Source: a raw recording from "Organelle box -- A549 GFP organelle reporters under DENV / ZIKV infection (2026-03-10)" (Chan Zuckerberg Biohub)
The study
Live A549 human lung adenocarcinoma cells, each well carrying one GFP-tagged organelle marker (NPM1, H2BC21, ACTB, SLC3A2 or G3BP1), are imaged in 3D every 6 h on a spinning-disk confocal, in two uninfected wells, one Dengue-virus well and one Zika-virus well per marker.

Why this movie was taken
It is one of 16 fields from Dengue well C4 with the SLC3A2 marker; other fields cover Zika (D4) and uninfected controls (A4, B4), allowing comparison across conditions. Left: GFP-SLC3A2, a plasma-membrane marker, as a maximum projection that may not span the whole cell depth (gamma 0.7; brightest parts can saturate). Right: label-free phase, one plane, reconstructed from brightfield. Scale 0.353 µm per pixel. Four frames: 0, 6, 12 and 18 h after the first; filming began a few hours after virus was added (exact delay and dose not given). No channel reports which cells are infected. Cells can move, divide or detach unseen between frames. Bleaching, drift and focus are uncorrected. Fields of one well may overlap and are not independent replicates. The field was not chosen for what it shows and may be uneventful.

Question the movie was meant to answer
Over 18 h in a Dengue-exposed well, do the membrane-marker signal, cell shape or cell number change, and if so does this differ from uninfected wells?

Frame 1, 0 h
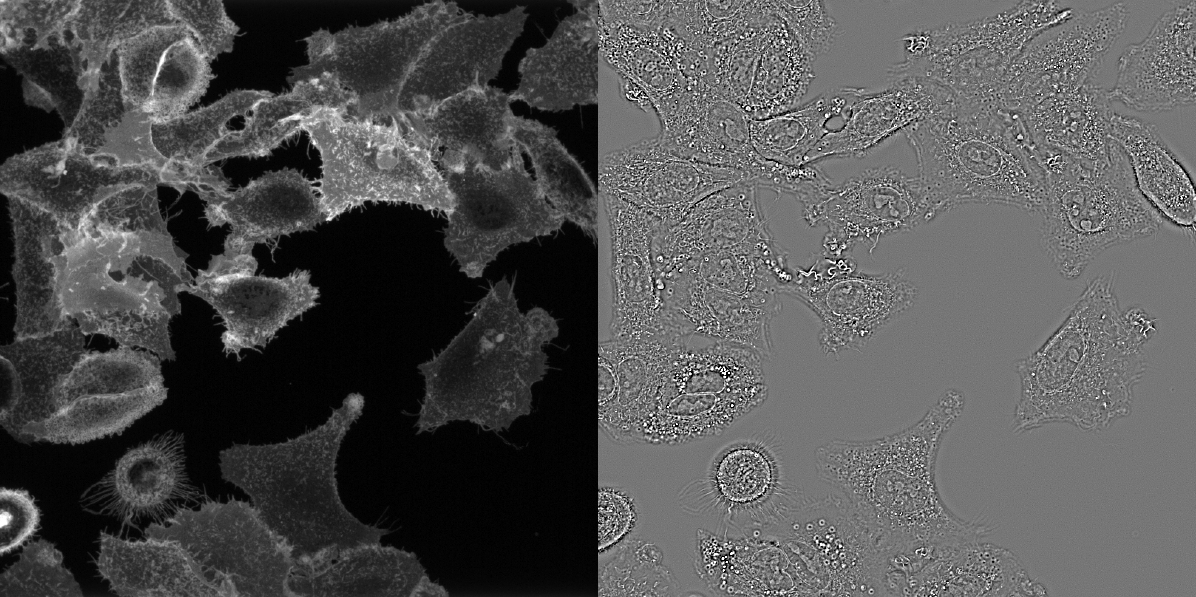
The system is a patchy layer of A549 lung epithelial cells whose surface is outlined by GFP-SLC3A2 (CD98 heavy chain). From other work, this glycoprotein is made in the ER, pairs with light chains such as LAT1 to exchange amino acids across the plasma membrane, and also binds β-integrins, linking nutrient supply to adhesion (PMC10562705). Dengue enters by endocytosis, replicates on remodelled ER and leaves through the secretory pathway, so infection could alter the marker's delivery, cell adhesion or survival. The experiment asks whether any of these shifts over 18 h.

At this first time point most cells look well attached. They are flat and spread, with intact nuclei and nucleoli in phase, and the marker traces short, microvillus-like surface projections, fine filopodia at free edges and thin bridges between neighbours. Marker level varies between adjacent cells, probably through unequal expression or membrane folding, so brightness alone cannot identify infection. The dim centres over some nuclei may mean the projection misses the upper membrane.

Two cells are round. One remains tethered by radiating retraction fibres, and dense rod-like bodies at its centre resemble condensed chromosomes, which suggests mitotic rounding, though early detachment is not excluded. The other is cut by the field's edge and carries some of the brightest marker in the field. Close pairs sharing a bright membrane may be recent daughters. Several cells contain conspicuous vesicles or droplets, which are not specific to dengue.

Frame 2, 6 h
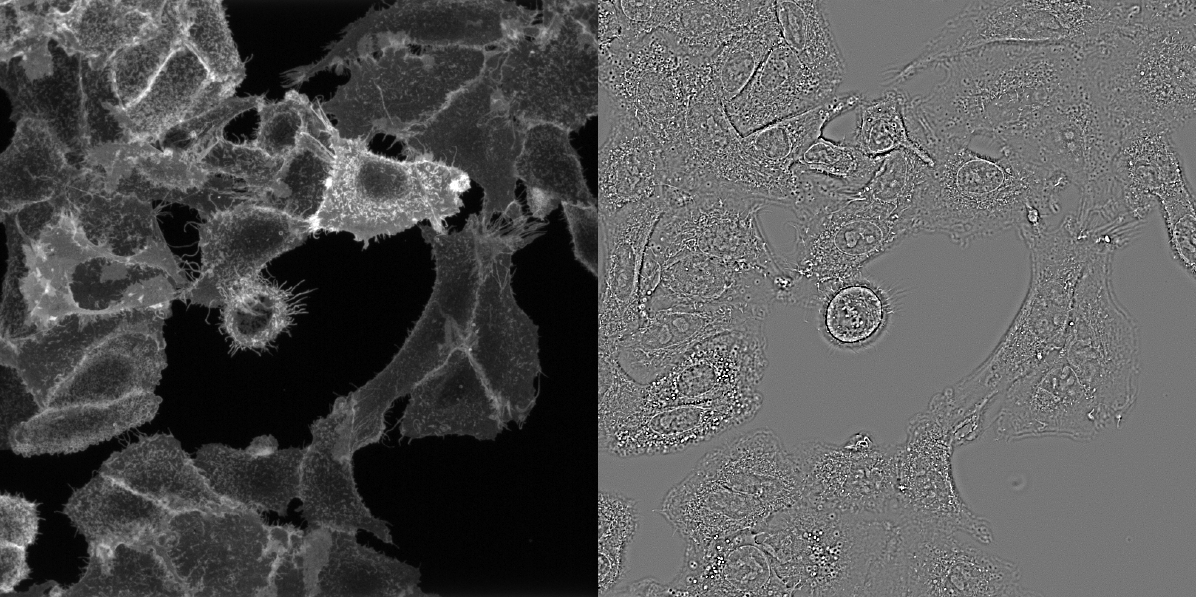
The layer is still proliferating and spreading, with no obvious cell loss; marker-covered area has grown from about 54% to 64% of the field. Where the tethered round cell stood, two flat cells now share a marker-rich border. They are probably its daughters, which favours mitosis over early detachment, although the division itself fell between frames. The round cell at the field's edge has likewise given way to two adjoining cells with a bright common border. The spread cell at the inner edge of the gap has apparently rounded up in turn. Its actin-supported retraction fibres still carry SLC3A2 membrane, and a cluster of dense bodies in its centre in phase could be condensed chromosomes, so mitotic entry is likelier than virus-induced rounding.

The isolated cell's territory now holds several closely joined cells, one stretched toward the lower group. Migration, division or both could explain this, and six-hour gaps prevent tracing lineage. Straight, marker-rich borders probably mark apposed or folded membranes at contacts.

The high-expressing cell remains much brighter than its neighbours, suggesting a stable difference in expression. Its newly dim nuclear region probably reflects a taller cell rising beyond the projection rather than marker loss. Nothing here identifies a dengue effect.

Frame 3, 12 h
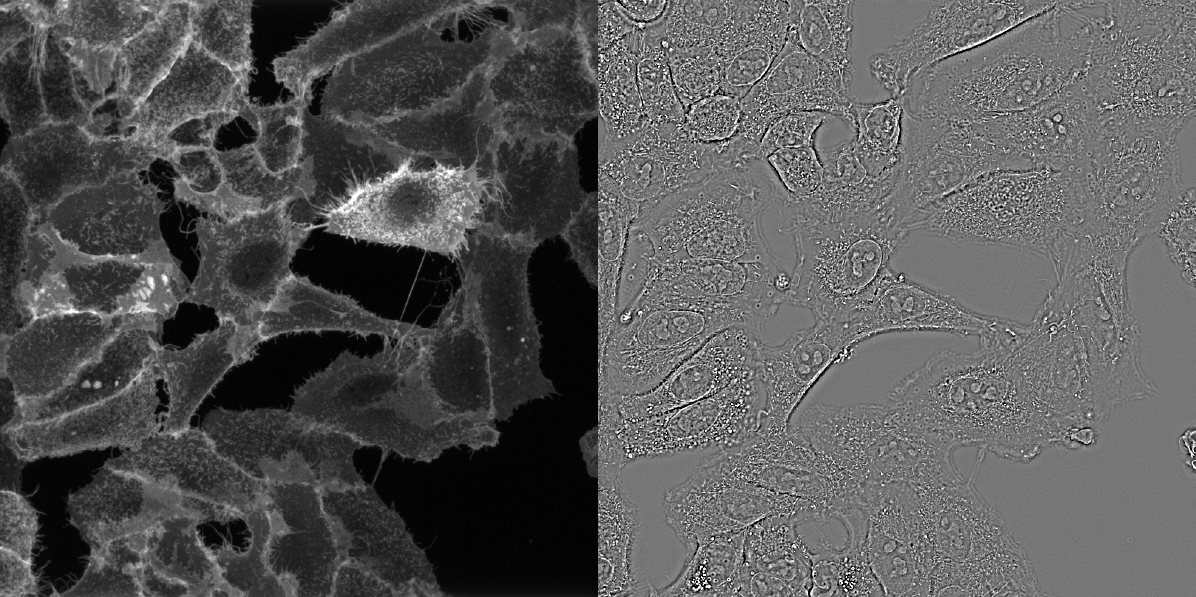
The layer keeps proliferating and closing its gap. Where the rounded cell was tethered, two flattened cells now meet at a common point, each with a clear nucleus in phase. They are probably its daughters, which strengthens the mitotic reading over virus-induced rounding, though division again fell between frames. One has stretched across the gap to the opposite cells, splitting it in two. From other work, newly divided cells regain integrin adhesions and extend by actin-driven protrusion.

Across the gap, the long cell along its edge has apparently shifted or been replaced by a broad, thin cell spreading inward. Fine SLC3A2-positive threads there could be retraction fibres left by moving cells. The straight thread from the high-expressing cell could also be a nanotube-like bridge.

That cell stays bright, consistent with stable expression. A few cells on the left show compact marker-rich patches, perhaps folded or internalised membrane. Without infection labels or control fields, none of this can be assigned to dengue.

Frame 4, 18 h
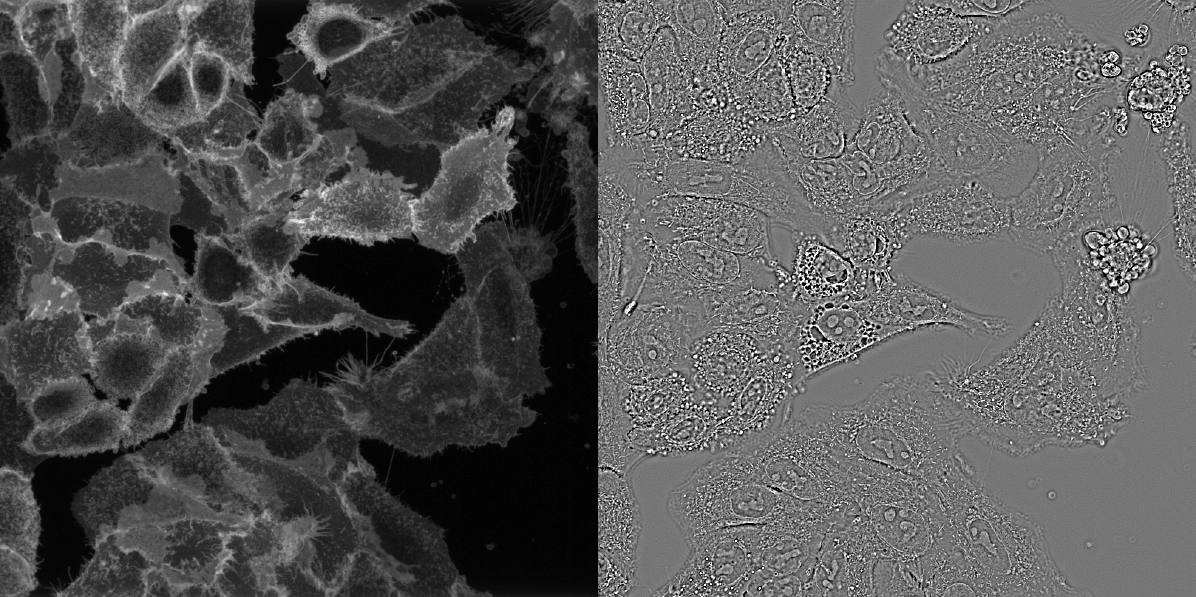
The layer now shows its first clear cell death alongside continued proliferation. Along the right side, at least two flat cells have apparently collapsed into clusters of phase-dense blebs. Radiating SLC3A2-positive retraction fibres and newly bare substrate mark their former spread, and faint marker still rims the blebs. This looks like apoptosis, in which caspase-driven actomyosin contraction blebs the membrane as adhesions fail.

The high-expressing cell has probably divided. Two adjoining bright cells share a marker-rich border, 28 and 42% dimmer on average than the parent. Together they span about 1,740 µm² against 1,300 and hold roughly 85% of its signal, as expected if marker was shared and spread out; other cells barely dimmed, so bleaching adds little. The vesicle-rich pair on the left has become four vesicle-rich cells, probably by division too.

The cell bridging the gap has released its far end, rejoining the two openings, though thin threads still tether its tip to the far cells. At least two central cells, one probably its sister, are newly packed with large vacuoles. Their lumens look less dense than the cytoplasm in phase, so swollen ER or endosomes are likelier than lipid droplets. Zika infection can swell ER into such vacuoles in other cells (PMC6971992), so dengue is a plausible cause. Three uninfected fields show neither vacuolated cells nor bleb clusters, but those cells are sparser and ordinary stress remains possible.

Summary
SLC3A2 supports amino-acid transport and integrin adhesion at the surface of A549 cells; here its GFP tag reports surface shape and contacts. From 0 to 12 h the layer mainly grew and spread. Two round cells at 0 h, one tethered and one at the field's edge, were each replaced by an adjoining pair at 6 h, and a cell rounded at 6 h by probable daughters at 12 h, one of which bridged the gap. Dense, chromosome-like bodies in the two fully visible round cells and their replacement by spread cells favour mitosis over virus-induced rounding, although no division was seen directly. The brightest cell kept its high signal until 12 h, then was replaced by two dimmer, adjoining cells at 18 h, probably its daughters. By 18 h the bridge had released its far end, some central cells contained large vacuoles, and at least two cells on the right had apparently collapsed into bleb clusters, probably by apoptosis. Growth and movement thus continued beside late, local death.

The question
This movie answers partly. Cell shape changed: cells rounded, respread and stretched (0 to 12 h), then some vacuolated or blebbed (18 h). Marker-covered area rose from about 54% to 72% by 12 h, then slipped to 68%. Cell number apparently rose, with local loss at 18 h; movement across the field edges prevents an exact balance. The marker stayed at the surface of most cells, its typical level falling only about 7% over 18 h, within the −8% to +8% of three uninfected fields. Its clearest drop was in the brightest lineage at 18 h, where division and spreading explain most of it. Rounding and respreading also occur in uninfected wells. Vacuolated cells do not appear in those three fields but do appear at 18 h in two other fields of the dengue well; bleb clusters are absent from the same controls. This hints at a dengue-associated change, but the controls are sparser, the dengue fields share one well, and no label shows which cells are infected.

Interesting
First, large vacuoles appeared in neighbouring central cells at 18 h, one probably the sister of the bridging cell. Their lumens look less dense than the cytoplasm, which suggests swollen endosomes or dilated ER more than lipid droplets. Zika makes ER-derived vacuoles before a paraptosis-like death (PMC6971992); whether dengue does so here is a guess. Dextran uptake, ER and lipid dyes, and dengue NS3 or double-stranded RNA staining, compared with density-matched controls, would separate these.

Second, two separated cells on the right probably died within the same six hours, leaving SLC3A2-positive fibres. Their blebs keep thin marker rims, about as bright as the flat parents rather than brighter, although a collapsed cell should concentrate its membrane. The bodies may rise beyond the projection, or some marker may have been shed or degraded. Confidence is moderate for apoptosis and low for marker loss. Full-depth stacks with a caspase-3 reporter and infection label would test both.

Third, on the left, smooth marker-rich sheets persist from 0 to 18 h beside cells covered in microvillus-like projections, with compact patches brightest at 12 h. They may be thin lamellae overlapping neighbours, or internalised marker; confidence is low. Z-sections, surface-only antibody labelling and mosaic labelling would distinguish them.

